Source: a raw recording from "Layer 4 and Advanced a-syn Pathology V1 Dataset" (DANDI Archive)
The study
Alpha-synuclein preformed fibrils, which seed Lewy-like aggregates, were injected into mouse primary visual cortex (V1), and neuronal calcium was imaged there in vivo: layer 4 at 3-6 months after injection, and Thy1-jRGECO1a mice at 11-13 months.

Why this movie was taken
It is one of many recordings collected to follow V1 activity, and was not chosen for what it shows. Live Thy1-jRGECO1a mouse 1160, 12 months after injection; the file does not say whether it got fibrils or was a control. Two-photon imaging of jRGECO1a, a red calcium indicator in excitatory neurons that brightens when they fire; it does not label aggregates. The run is labelled DG, read as drifting gratings; stimulus times are not stored. Left: fluorescence, fixed contrast. Right: same field, rise above each pixel's 30th percentile in this clip, 0% (black) to +34% (white); fine speckle is noise, embossed edges are tissue motion. Clip time 0-59.6 s, 150 frames, 0.4 s apart, from late in the run (raw frames 879-1478 of 1500). Four raw frames averaged per frame, smoothed in time and space, rigidly aligned (largest shift 1 px); bleaching uncorrected. Scale not recorded; the view may be rotated or mirrored.

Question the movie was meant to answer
Which cells or spots, if any, change in calcium signal during the run, when, and are changes isolated or shared across the field?

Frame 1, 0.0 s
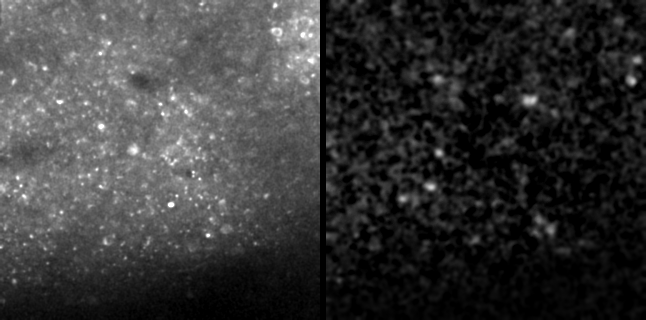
Excitatory neurons of mouse visual cortex fill this field, their cell bodies set in a neuropil of dendrites and axons. When a neuron fires, calcium enters through voltage-gated channels and binds jRGECO1a, which brightens within tens of milliseconds. In other Thy1-jRGECO1a mice the signal falls by half about 0.1-0.2 s after the last response to a grating [PMC6181368], so a rise lasting a second or more implies continued firing or slow calcium clearance. In V1, drifting gratings normally drive cells tuned to their orientation and direction, so responses should be selective. The wider study asks whether seeded alpha-synuclein pathology alters such activity, but this mouse's treatment is unknown and aggregates are unlabelled.

A few neurons appear as rings, clearest in the cluster at one corner, because the indicator carries a nuclear export signal and stays out of the nucleus. The many compact bright puncta may be neurites in cross-section or indicator stored in lysosomes, which is known for this line [PMC6181368]; age pigment could add to them. Dark patches are probably vessels or their shadows.

Activity is now sparse: a handful of separate spots stand above their own baseline, including ones at the ringed cluster and at a faint round cell near the dim margin, with no strong field-wide rise. The brightest bodies in the fluorescence view show no matching rise, so their brightness reflects indicator content or resting signal rather than firing now.

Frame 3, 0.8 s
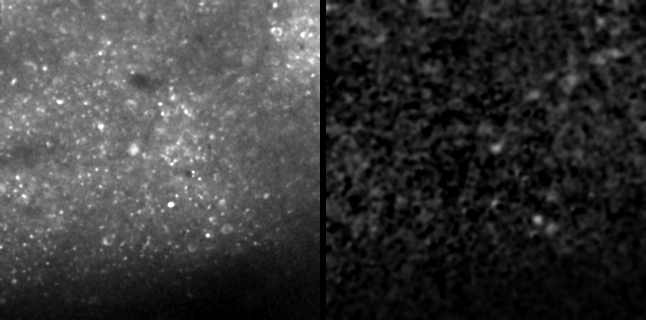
Activity passes among a few separate sites rather than rising across the population. Several spots active at the start, including those by the ringed cluster and two on the far side of the field, have sunk to near background within 0.8 s. The brightest has faded more gradually to a weak glow. Such falls fit brief firing that has ended, as calcium is pumped out and unbinds from jRGECO1a, although the first frame is also noisier.

Meanwhile, a small site among the central puncta brightens across successive frames, and another toward the ringed cluster appears at 0.4 s and is already weaker. The central site is too small to assign to a cell body, so it may be a neurite. The pair at the faint round cell near the dim margin stays raised throughout, suggesting repeated firing or slow clearance there. These staggered time courses argue against a shared drive, but without stimulus times they cannot be tied to a grating.

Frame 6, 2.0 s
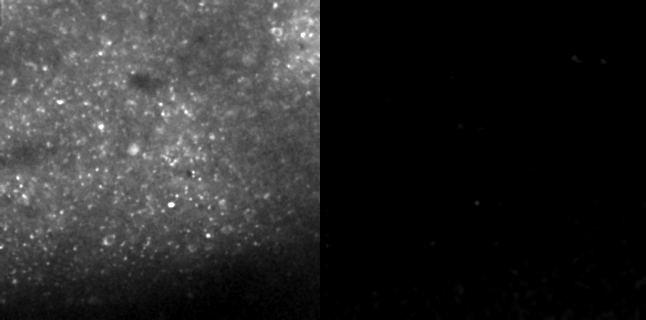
The whole field now falls to or below its own baseline, the first shared change in the clip. Between 1.2 and 2.0 s the diffuse neuropil signal drops by about 9% almost everywhere, while the contrast of the compact puncta above their surroundings falls only about 3%. Dimmer illumination or absorption by blood would dim puncta and neuropil alike, and a focus shift large enough to matter should blur the puncta. The fall is therefore mostly a loss of calcium signal in dendrites and axons, as when shared input weakens; a small focus change may add to it. The presumed vessel patch looks darker because the signal around it sinks, and the round cell near the dim margin weakens too.

Against this fall, two neighbouring sites just outside the ringed cluster rise by 1.2 s, stay raised at 1.6 s and barely remain above baseline at 2.0 s. The larger overlies a faint round body, probably a neuron that fired. The central site and the pair at the dim margin had already weakened by 1.2 s, before most of the shared drop, consistent with calcium clearance.

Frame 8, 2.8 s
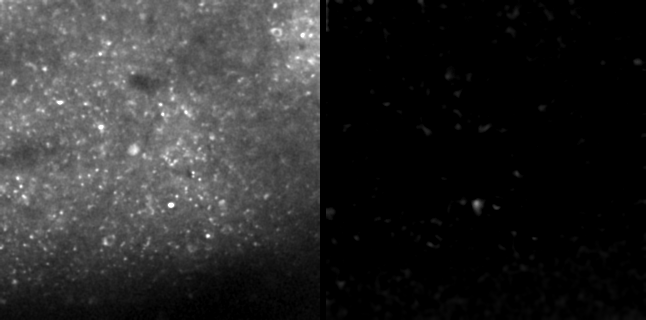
One site beside the brightest compact body now gains calcium signal steadily. It is a trace at 2.0 s, distinct at 2.4 s, and the strongest rise in the field by 2.8 s, spreading to roughly the size of a small cell body. This gradual build-up against a neuropil still mostly at or below baseline fits a neuron firing repeatedly, with calcium accumulating faster than it is cleared. Its outline in the fluorescence view is too faint to exclude a patch of dendrites. The bright neighbour shows only a thin crescent at its edge, probably movement rather than firing.

From 2.4 s a broken line of weak spots appears beside and beyond the presumed vessel, followed by scattered flecks by 2.8 s. These could be active neurites, but several are arcs along puncta, and some rings blur again, so tissue shift is at least as likely. The pair outside the ringed cluster has largely faded, consistent with calcium clearance.

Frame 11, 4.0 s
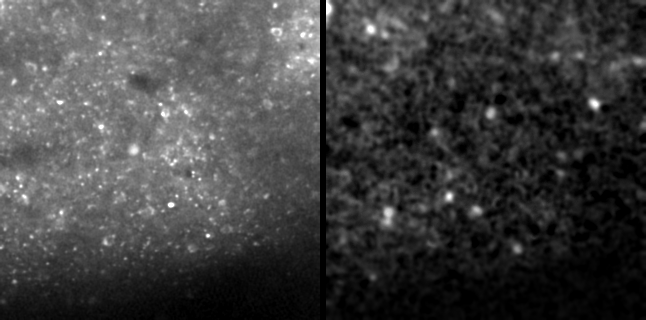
The population moves out of its lull: neuropil signal returns across most of the field from 3.2 s, and by 4.0 s separate neurons stand out above it. Several new rises overlie rings or faint round bodies, including one among the central puncta, one toward the ringed cluster and one near the dim margin, so these are probably cell bodies taking in calcium as they fire. The diffuse signal gains about 14% between 2.0 and 4.0 s while the puncta keep the same contrast, so a return of focus or of illumination explains little of it. Input shared by many dendrites and axons is the likelier cause.

The timing of single cells is not uniform. The site beside the brightest body stays strong to 3.6 s and fades by 4.0 s, while a small neighbour appears at 3.2 s and remains bright, and the other rises mostly build from 3.6 s. The fading site now matches a faint round body, making a neuron likelier than a dendrite patch. A slender streak with a spot at one end may be a dendrite.

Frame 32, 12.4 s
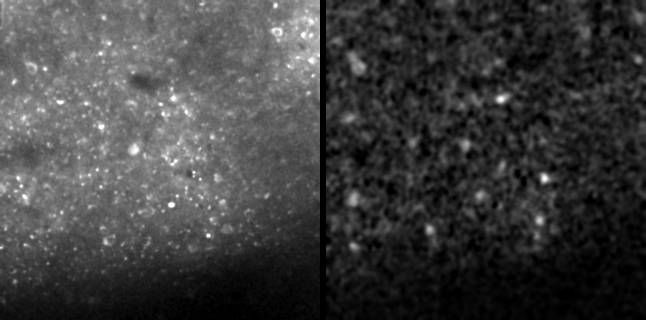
The population now rises and falls together at short intervals, and different neurons carry each rise. After a low at 5.6-6.0 s, neuropil signal climbs about 12% to a swell at 6.8-7.6 s, swells again at 9.6-10.0 s, sinks to near baseline at 11.2 s and partly recovers by 12.0 s. The bright puncta change contrast by only 1-2% over the rise and the last fall, so these are mostly swings in dendritic and axonal calcium, as shared input would give.

The clearest responder is a ringed neuron on the side opposite the ringed cluster. It rises with the first swell, is still moderately raised at 8.4 s, dips, then climbs to a plateau at 10.4-11.2 s before fading by 12.4 s. That plateau outlasts both the neuropil swell and the indicator's sub-second decay, so the neuron probably kept firing. A smaller neighbour nearer the field's edge peaks at about the same time.

Other cells follow their own course. A small body in the ringed cluster and a compact spot beyond the ringed neuron join the first swell only. A site near the dim margin peaks at 8.0-8.4 s, is lost by 9.6 s and returns at 10.0-10.4 s, consistent with separate firing bouts. By 12.0-12.4 s a ringed body beside the central puncta rises, along with a few other spots, some possibly neurites.

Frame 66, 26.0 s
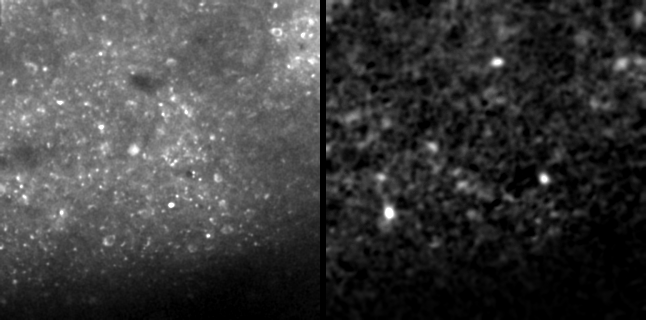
The population has settled into a rhythm of shared rises and falls about 4 s apart. Neuropil swells peak near 15.2, 20.0 and 24.0 s, with lows near 14.0, 17.8, 21.8 and 25.2 s. Each swing changes the diffuse signal by roughly 7-11%, while puncta contrast shifts by 2-5%, the most in the last fall, where a slight focus change may contribute. So regular a pulse of dendritic and axonal calcium would fit input driven by a repeating grating sequence, although the stimulus times are missing.

Different neurons join each swell. At 15.2 s the neuron beside the brightest compact body leads with several small sites around it. At 20.0 s the ringed neuron opposite the ringed cluster rises with its smaller neighbour and two sites among the central puncta. At 23.6-24.0 s the ringed neuron responds again, this time with a compact spot beyond it, while the smaller neighbour stays near baseline. The ringed neuron's input thus recurs, but its partners change.

The ringed body beside the central puncta keeps a different course: it peaks at 22.8 s, weakens, and is climbing strongly again at 26.0 s, which a shared drive alone would not produce. Two further sites strengthen from 25.6 to 26.0 s, even though the surrounding neuropil is low at first. One coincides with a round body beyond the presumed vessel, probably a firing neuron. The other follows weak activity beside it from 24.4 s and may be a neuron or neurite.

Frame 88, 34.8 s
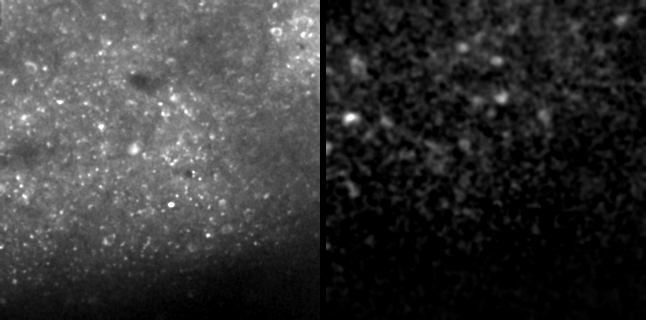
A neuron beside the central puncta produces the largest rise so far, while the shared rhythm continues around it. The ringed body that was climbing at 26.0 s reaches nearly 70% above its surroundings' trend at 27.6 s and returns to baseline by 29.6 s, with neuropil only modestly raised. Its body stands out in the fluorescence view, so this is firing in one cell rather than a field-wide effect.

The population then makes its strongest swell yet, peaking at 31.6 s, and falls almost wholly below baseline at 33.6-34.4 s. The neuron beside the brightest compact body, probably the one active at 2.8 s, is strong at 30.8-31.6 s and has nearly faded by 32.4 s. The ringed neuron opposite the ringed cluster stays high to 32.4 s and fades by 33.2 s. The round body beyond the presumed vessel, a site among the central puncta and one at the edge of the dim margin also join, the last outlasting the swell's peak. A site at the edge of the large bright central body rises at 32.8-33.2 s, during the fall; it may be a neighbouring neuron or dendrite, or movement of that body.

From 32.0 to 34.0 s the diffuse signal falls by about 17% while puncta contrast changes by about 1%. That argues against defocus, dimmer light or blood absorption and for a real loss of neuropil calcium, a network lull. At 34.8 s signal returns mainly away from the dim margin, led by the compact spot near the field's edge.

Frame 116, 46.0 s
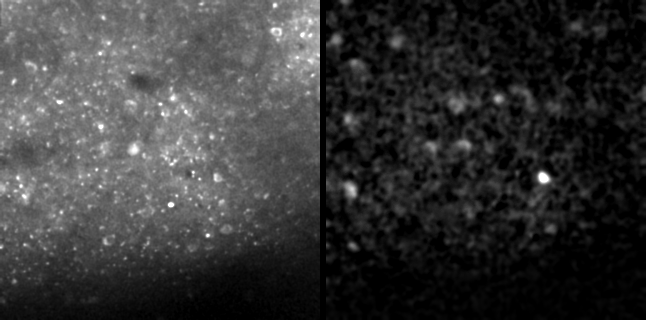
A neuron beside the central puncta fires strongly at 46.0 s, after three more shared swells. It is near baseline at 45.6 s, and 0.4 s later its body stands out even in the raw fluorescence, while neuropil recovers only modestly. That onset fits a burst of firing with rapid calcium entry. The same cell joined the swell at 36.0 s and rose more weakly at 42.4-44.0 s.

The population swells at 35.2-35.6 s, collapses to its deepest low yet at 38.0 s, recovers moderately at 40.0 s, dips at 41.6 s and swells again at 43.2 s, close to the earlier 4 s rhythm. The fall to 38.0 s removes about 19% of the diffuse signal but only about 4% of puncta contrast, so it is mainly neuropil calcium that is lost. The ringed neuron opposite the ringed cluster responds strongly at 35.6 and 43.6 s but hardly at 40.0 s, so it does not simply copy the shared swell. The compact spot that led the recovery at 34.8 s peaks at 35.6-36.0 and 43.2 s, then rises a second time at 45.2 s as neuropil falls, which indicates renewed firing rather than slow clearance.

The edge of the large central body brightens again as the field falls, from 44.8 s. Its crescent shape at 46.0 s strengthens the case for movement, though a neighbouring neuron remains possible.

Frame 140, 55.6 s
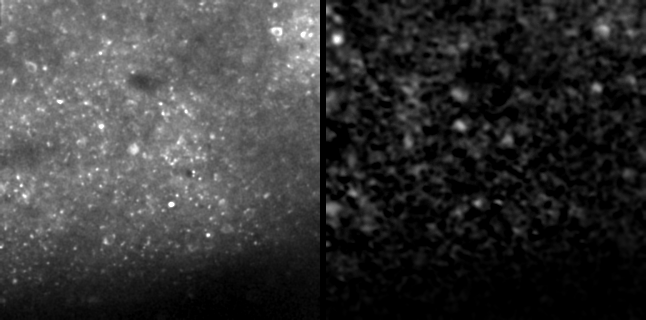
The neuron beside the central puncta completes its burst, and the shared rhythm then misses a beat. That cell peaks at 46.4 s, about 80% above its baseline and the largest rise of the clip so far, and is back near baseline by 47.6 s, as expected once firing stops and calcium is cleared. Neuropil swells at 46.4 s and again at 48.8 s, but no swell follows around 52 s: from 51.6 to 53.6 s almost all of it is at or below baseline. Puncta keep their contrast through this long low, so neuropil calcium has fallen rather than focus been lost.

Two neurons near the ringed cluster ignore the lull. One is raised from 49.6 to 51.2 s. A second, compact and closer to the cluster, rises as the first fades, stays up through the low and weakens by 54.4 s. The ringed neuron opposite the ringed cluster is silent from 48 to 54 s. A site beside the brightest compact body strengthens around 54.0-54.8 s, then weakens.

Signal returns from 54.0 s, first as fine flecks that partly reflect a small tissue shift, and least toward the dim margin. By 55.2-55.6 s the strongest responder is the round body at the opposite edge, the same smaller neighbour that fired with the ringed neuron at 10.4 and 20.0 s. A large ringed neuron in the cluster and two sites between the presumed vessel and the large central body also rise.

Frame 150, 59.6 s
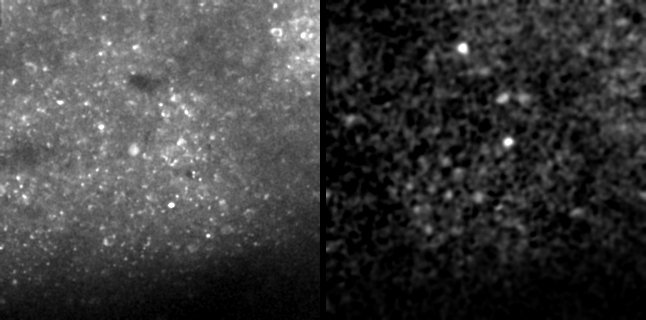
The population goes through one more swell and deep low, and the active set changes again as the clip ends. Neuropil signal peaks around 56.8 s, when the ringed neuron opposite the ringed cluster rises once more together with its smaller neighbour. Both cells near the ringed cluster that were active during the last lull join at the same peak, so shared input now reaches cells that had been firing apart from it.

The fall is spatially uneven at 57.6 s, more advanced around the centre and toward the ringed cluster's side, then nearly complete by 58.4-58.8 s. It takes about 14% of the diffuse signal but about 3% of puncta contrast, so most of it is a drop in neuropil calcium, probably a network lull. One small body in the ringed cluster does the opposite: it brightens as the field falls, from 58.0 s, peaks at 58.4 s in both views and is gone by 59.6 s. It probably fired a brief bout of its own.

At 59.6 s two compact sites dominate, with a weaker pair between. The one beside the central puncta also fired at 20.0 and 31.6 s, so it is a returning cell; the other, nearer the field's edge, makes its largest rise of the clip. Several match bodies now clearer in fluorescence, so firing is probable.

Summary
Excitatory neurons carry jRGECO1a, so calcium entering as they fire appears as brightening that halves within a few tenths of a second once firing stops [PMC6181368, PMC4846379]. Cell-body activity here was sparse and kept changing hands: a few sites rose at 0.0 s, one beside the brightest compact body built up by 2.8 s, and others took over by 12.4 s. The ringed neuron opposite the ringed cluster was the most repeatable responder, with strong bouts near 7, 11, 16, 20, 24, 32, 36, 43.5 and 57 s. A neuron beside the central puncta, raised at 12.4 s, fired strongly at 27.6 s and gave the largest rise of all at 46.4 s, about 80% above baseline. Two other compact sites dominated at 59.6 s.

Neuropil signal swelled and sank across the field about every 4 s, by 6-22% at each swing, with deep lows near 2, 14, 34, 38, 52-53 and 58.5 s. Compact puncta hardly changed contrast during these swings, so they are mostly calcium in dendrites and axons, not focus, illumination or blood absorption.

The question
The movie answers it largely. Isolated changes are clear: one neuron leaves baseline within 0.4 s at 46.0 s while the neuropil recovers only modestly, others stay raised through the 51.6-53.6 s low, and a small body in the ringed cluster fires at 58.4 s while the field is dark. Shared changes are also clear, and probably visual. The 4 s rhythm dominates this run and another gratings run from this mouse, and is the largest component in one of two gratings runs from other mice. In all four the swells fall at nearly the same point of a 4 s cycle counted from the start of the run, within about 0.4 s. Two spontaneous runs, one from this mouse, lack a clear 4 s component. Strong neuropil responses to gratings are known in mouse V1 [PMC5519560]. Without stimulus times or treatment, the movie shows neither orientation tuning nor any effect of alpha-synuclein. Some small spots may be neurites or movement, and slight tissue motion is present, most at 52-56 s.

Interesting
1. The ringed neuron joins most 4 s swells but is weak near 28 and 40 s and absent near 4, 48 and 52 s, when the neuropil itself skips its 52 s swell. It could be broadly tuned, with some gratings failing to drive it, or arousal may vary. Confidence is moderate that the swells follow the stimulus cycle, low on the cause of the gaps. Test: align stimulus, locomotion and pupil records to each cycle.

2. The neuron beside the central puncta has its largest bouts at 27.6 and 46.4 s and does not keep the swells' rhythm, and two neurons by the ringed cluster fire on through the 49.6-54 s period. They may be driven by inputs other than the grating cycle, such as behavioural state. Confidence is high for local calcium, low for cause. Test: compare with interleaved blank trials and faster imaging with cell-attached recording.

3. The puncta, and the brightest compact body, do not follow calcium: pooled over about 180 puncta, contrast moves by only about a tenth of the neuropil's relative change. Indicator stored in lysosomes would behave this way and is known in these mice [PMC6181368]; age pigment, or a silent or unhealthy cell for the large body, are alternatives. Confidence is moderate that they are unresponsive, low on identity. Test: spectral imaging, then lysosomal and phosphorylated alpha-synuclein staining of the same sites.

